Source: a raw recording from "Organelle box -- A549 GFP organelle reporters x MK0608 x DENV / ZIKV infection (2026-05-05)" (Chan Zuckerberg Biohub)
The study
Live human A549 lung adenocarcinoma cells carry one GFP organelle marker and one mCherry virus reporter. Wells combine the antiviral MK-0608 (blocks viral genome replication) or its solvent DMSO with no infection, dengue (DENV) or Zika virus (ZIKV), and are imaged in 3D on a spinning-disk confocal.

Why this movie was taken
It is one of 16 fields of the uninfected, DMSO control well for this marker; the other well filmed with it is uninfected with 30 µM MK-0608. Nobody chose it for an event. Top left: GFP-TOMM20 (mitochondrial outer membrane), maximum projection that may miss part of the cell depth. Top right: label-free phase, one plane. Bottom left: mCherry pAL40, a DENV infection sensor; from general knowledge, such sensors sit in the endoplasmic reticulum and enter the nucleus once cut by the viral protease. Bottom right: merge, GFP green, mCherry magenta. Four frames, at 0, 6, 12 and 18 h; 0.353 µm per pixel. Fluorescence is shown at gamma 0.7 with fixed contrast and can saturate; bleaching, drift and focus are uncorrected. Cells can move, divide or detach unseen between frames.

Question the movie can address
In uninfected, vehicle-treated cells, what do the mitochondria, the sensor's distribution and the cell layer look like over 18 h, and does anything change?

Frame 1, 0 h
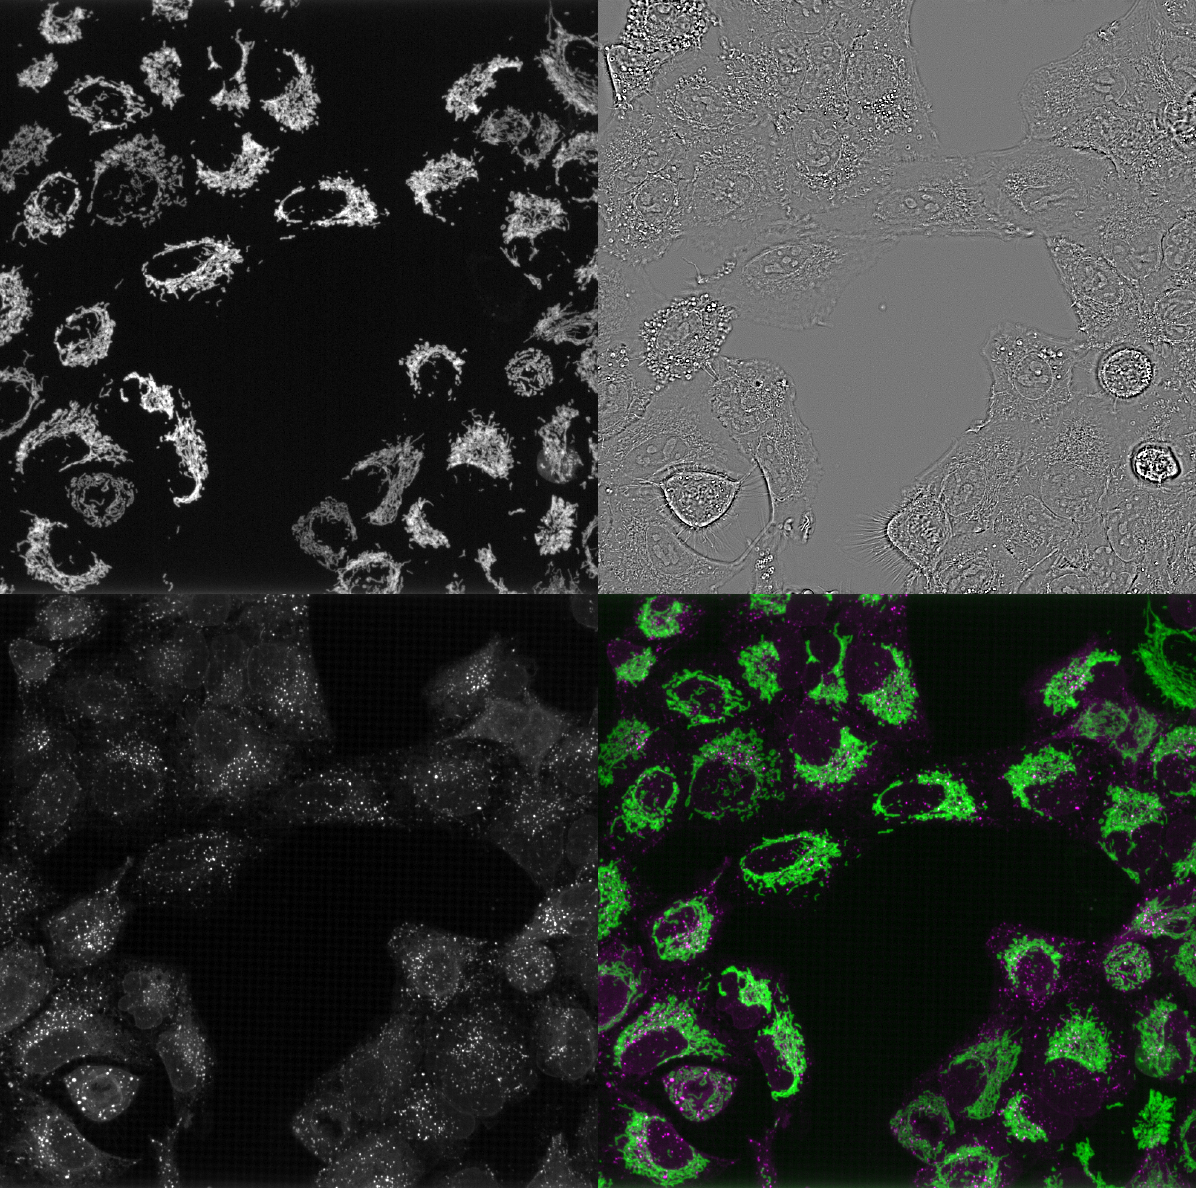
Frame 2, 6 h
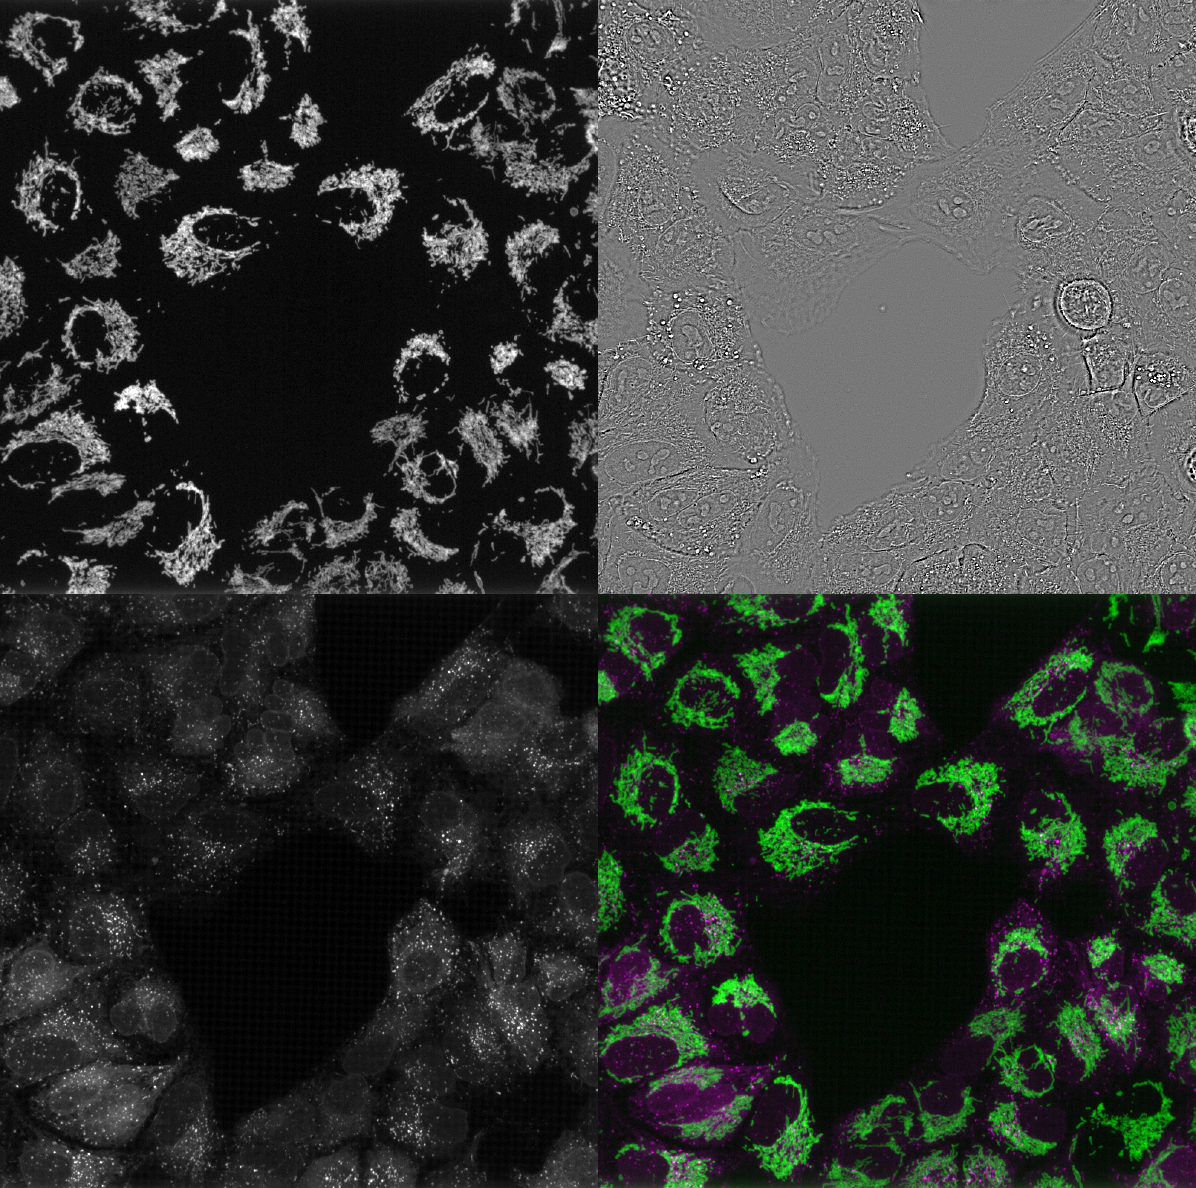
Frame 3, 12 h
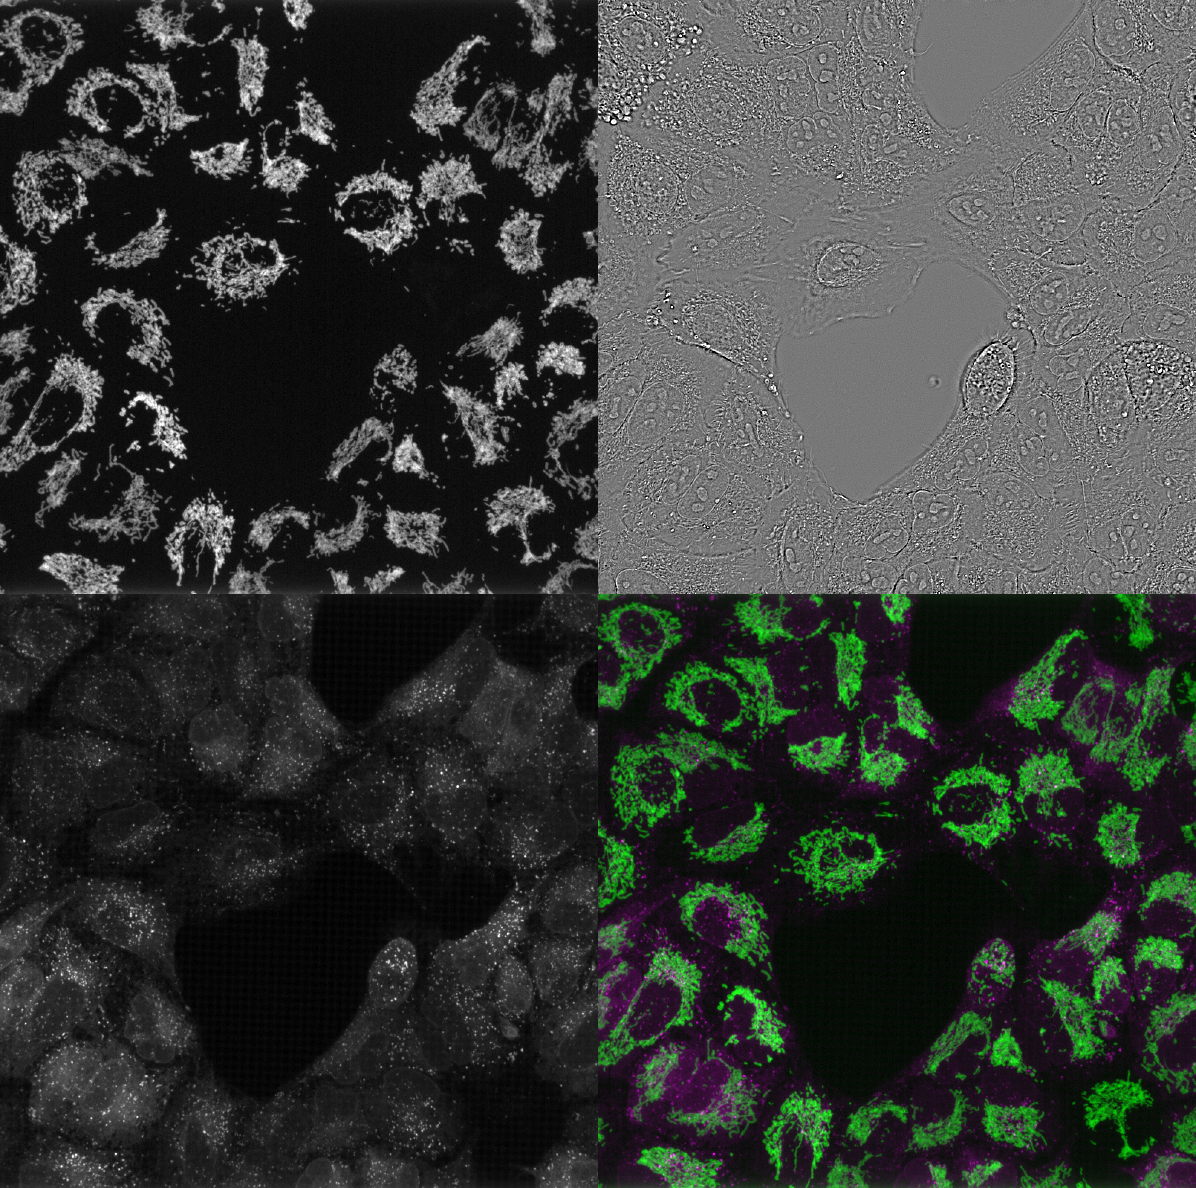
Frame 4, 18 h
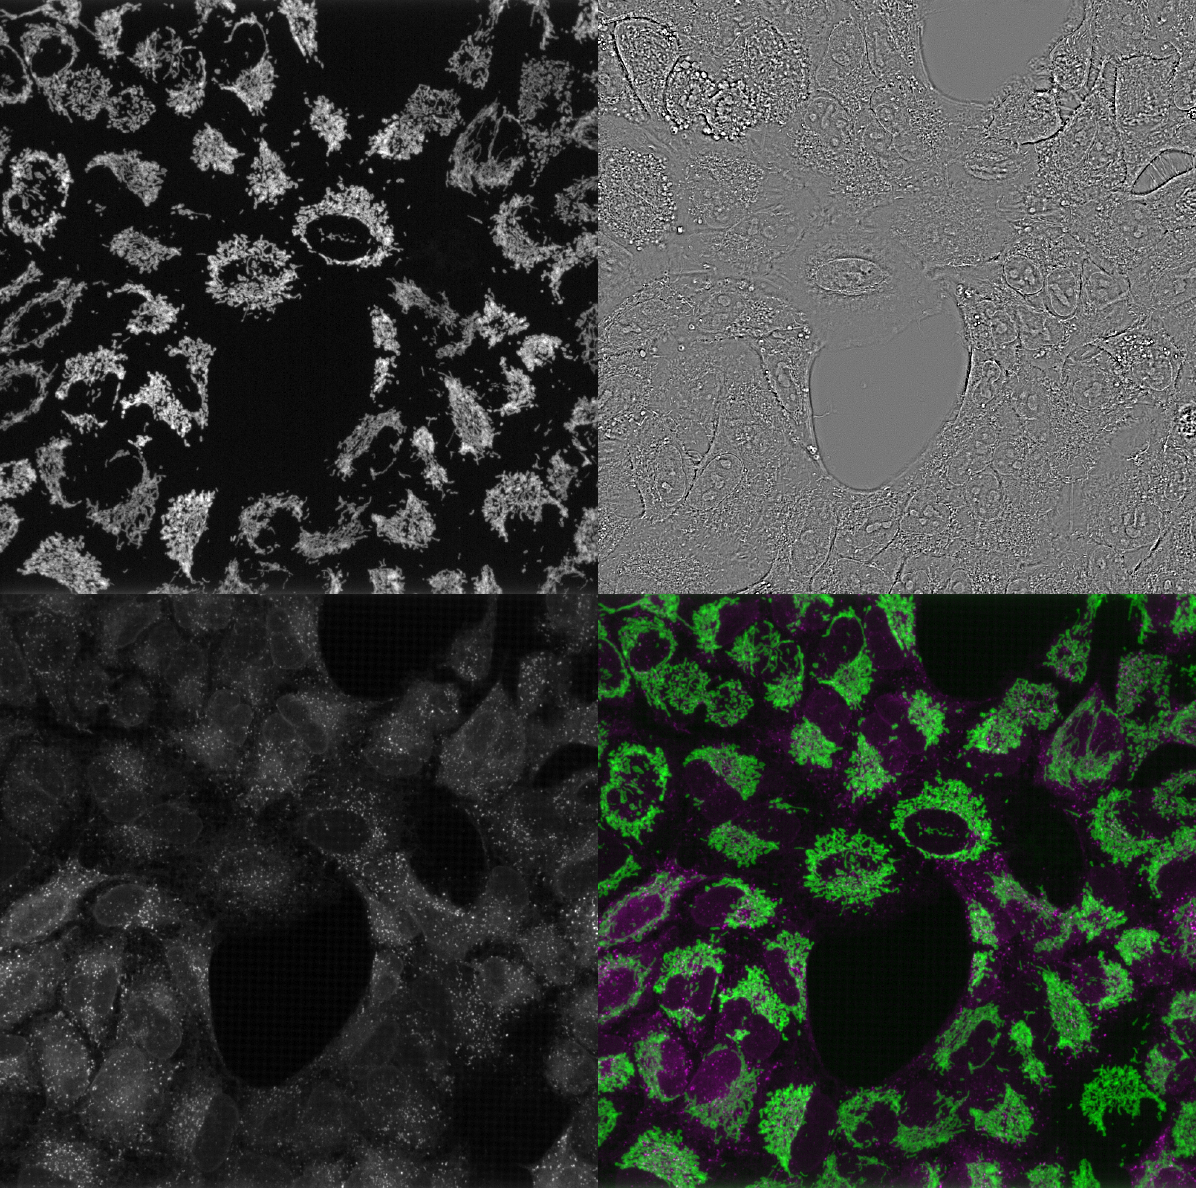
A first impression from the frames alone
The uncut sensor moves from bright puncta toward diffuse haze without virus and without filling nuclei. Seen: the brightest pAL40 puncta dim at each step while the diffuse cytoplasmic signal rises. The earlier measurement gave roughly 40% down and 30% up, with the same trend in other fields and in the MK-0608 well. No nucleus clearly exceeds its cytoplasm. Established: bleaching or defocus alone should not raise the haze. Inference: aggregates or lysosomal mCherry may turn over, newly made sensor may add to the diffuse pool, or a denser, thicker layer may add haze while puncta bleach. A baseline that drifts without virus could be mistaken for slow sensor activation.

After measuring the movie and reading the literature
Sensor spots dim while haze mostly tracks crowding
Over 18 hours without virus the bright red sensor spots dimmed in all 6 fields and in all 11 cells followed, while the diffuse red signal inside cells rose only slightly and most of the field's brightening came with cells filling empty space.

What cannot be tested comes first: no field was spared light, no lysosome marker was filmed, and no infected movie shows a filled nucleus. Causes are therefore inferred.

The dengue sensor appears as bright spots over a dim haze in these uninfected A549 cells. The first reader proposed that it moves from spots to haze, listing bleaching and a denser layer as alternatives.

The spots do dim. In the main movie the brightest lose 43% of contrast, while their number per area barely changes. This repeats in 5 of 5 other movies across two wells. In 11 cells followed by hand in two movies, the brightest spots dim in 11 of 11, though summed spot signal rises in 2. Blurring the first frame to the last frame's sharpness costs only 4% of integrated spot signal. A sensor-negative cell stays dark in this channel, so bleed-through is not the source.

The haze is less clear. The main field's haze rises 54%, but mitochondrial area rises 40% as a gap closes; in a field nearly covered from the start, haze rises 0.6% (C3_12). Over mitochondria, a sensor-independent mark of cell bodies, no movie of six shows a rise distinguishable from none. Against a flat haze, 8 of 11 followed cells gained some, median 9%, and a broader phase mask gave 46%. I conclude that crowding accounts for most of the field's rise and that a small rise within cells remains possible. Spots lose too little to supply the field's gain, at most about 13%, but in single cells with small gains transfer is not excluded.

The simplest account is two pools: a long-lived one in spots, perhaps lysosomal because mCherry persists there, and a diffuse one that is renewed. Bleaching would mark the first more lastingly. GFP also fades. A floating red particle stayed steady for 12 h, which weakly favours biological turnover; it is one object of unknown dye.

Nuclei show no trend toward filling, as in mock cells with related reporters. The nearest papers opened show no spot-dimming baseline in the passages read, and the record has no paper. What is left as new is only the size of a control drift: whole-field haze, or spot-to-haze ratio, should not be read as activation. Fields imaged only at 18 h would separate bleaching from turnover.

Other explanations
Transfer of sensor from puncta to haze: about 15% as a main cause. For: haze is up in 8 of 11 followed cells. Against: in the main field puncta lose 0.7 units while haze gains 5.6, so they could supply at most about 13%. That balance holds for the field, not each cell: where a cell's haze gain is small (A, R), its puncta loss is large enough to cover it (inference). Bleaching could also hide a transfer.
Biological turnover or reduced delivery without bleaching: about 40%. For: dimming at constant number; a floating red particle in C3_9 kept its signal over 0-12 h (31670/30632/31997) while punctate signal there fell 28%. Against: it is one particle of unknown dye, slightly saturated at 12 h and lower (22495) at 18 h.
Dilution by division: partial at most. Field punctate totals themselves fall 19-30% in 6 of 6 movies and 11 followed cells with no division apparent dim.
Focus or z-drift: small by the blur test; loss of depth range is not fully excluded.
Sensor activation: under 2%; no virus, no nuclear trend, but no positive control.

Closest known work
Nearest opened: PMC9640912, an ER-anchored dengue protease reporter in U2OS cells. Same: mock cells filmed 20 h without nuclear translocation or rise in ER signal. Differs: the translocating reporter is GFP and mCherry marks the ER; no puncta trend found in the passages read. It notes nonspecific mCherry proteolysis.
PMC5850402 (opened): Zika-cleavable GFP reporter in A549 cells; no translocation in mock cells; no puncta or bleaching found in the passages read.
PMC3931630 (opened): mCherry tags cleaved in lysosomes, with persistent fluorescence there; different protein, no dimming time course.
PMC10085801 (opened): red fluorescent proteins are stable and accumulate in lysosomes (worm).
PMC12336820 (opened): ER-subdomain reporters; no puncta baseline found.
PMC7871415 (abstract only): photobleaching in time-lapse.
Left as new: only the size of this baseline drift for this sensor and imaging setup.

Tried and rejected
Phase-texture cell mask (haze +46%): includes thin lamellae and dark zones that later fill and labels some fields 100% cell; kept as a contrary measurement. My first claim that haze within cells is flat: narrowed after following 11 cells. Automatic nuclei from mitochondrial holes often include gaps, so their maxima were not interpreted.
Could processing produce it? Gamma was undone; fixed contrast and saturation (0.047% falling to 0.0003% of cell pixels in main) only understate the dimming. Size reduction is the same in every frame. GFP is a maximum projection; whether the sensor panel is one is not stated. If so, thicker or overlapping cells would add haze, favouring crowding, and a drifting depth range could dim puncta, though their constant number argues against that. The raw 3D data were not available. Cells were followed by eye over 6-h gaps and one late match (S) is uncertain.

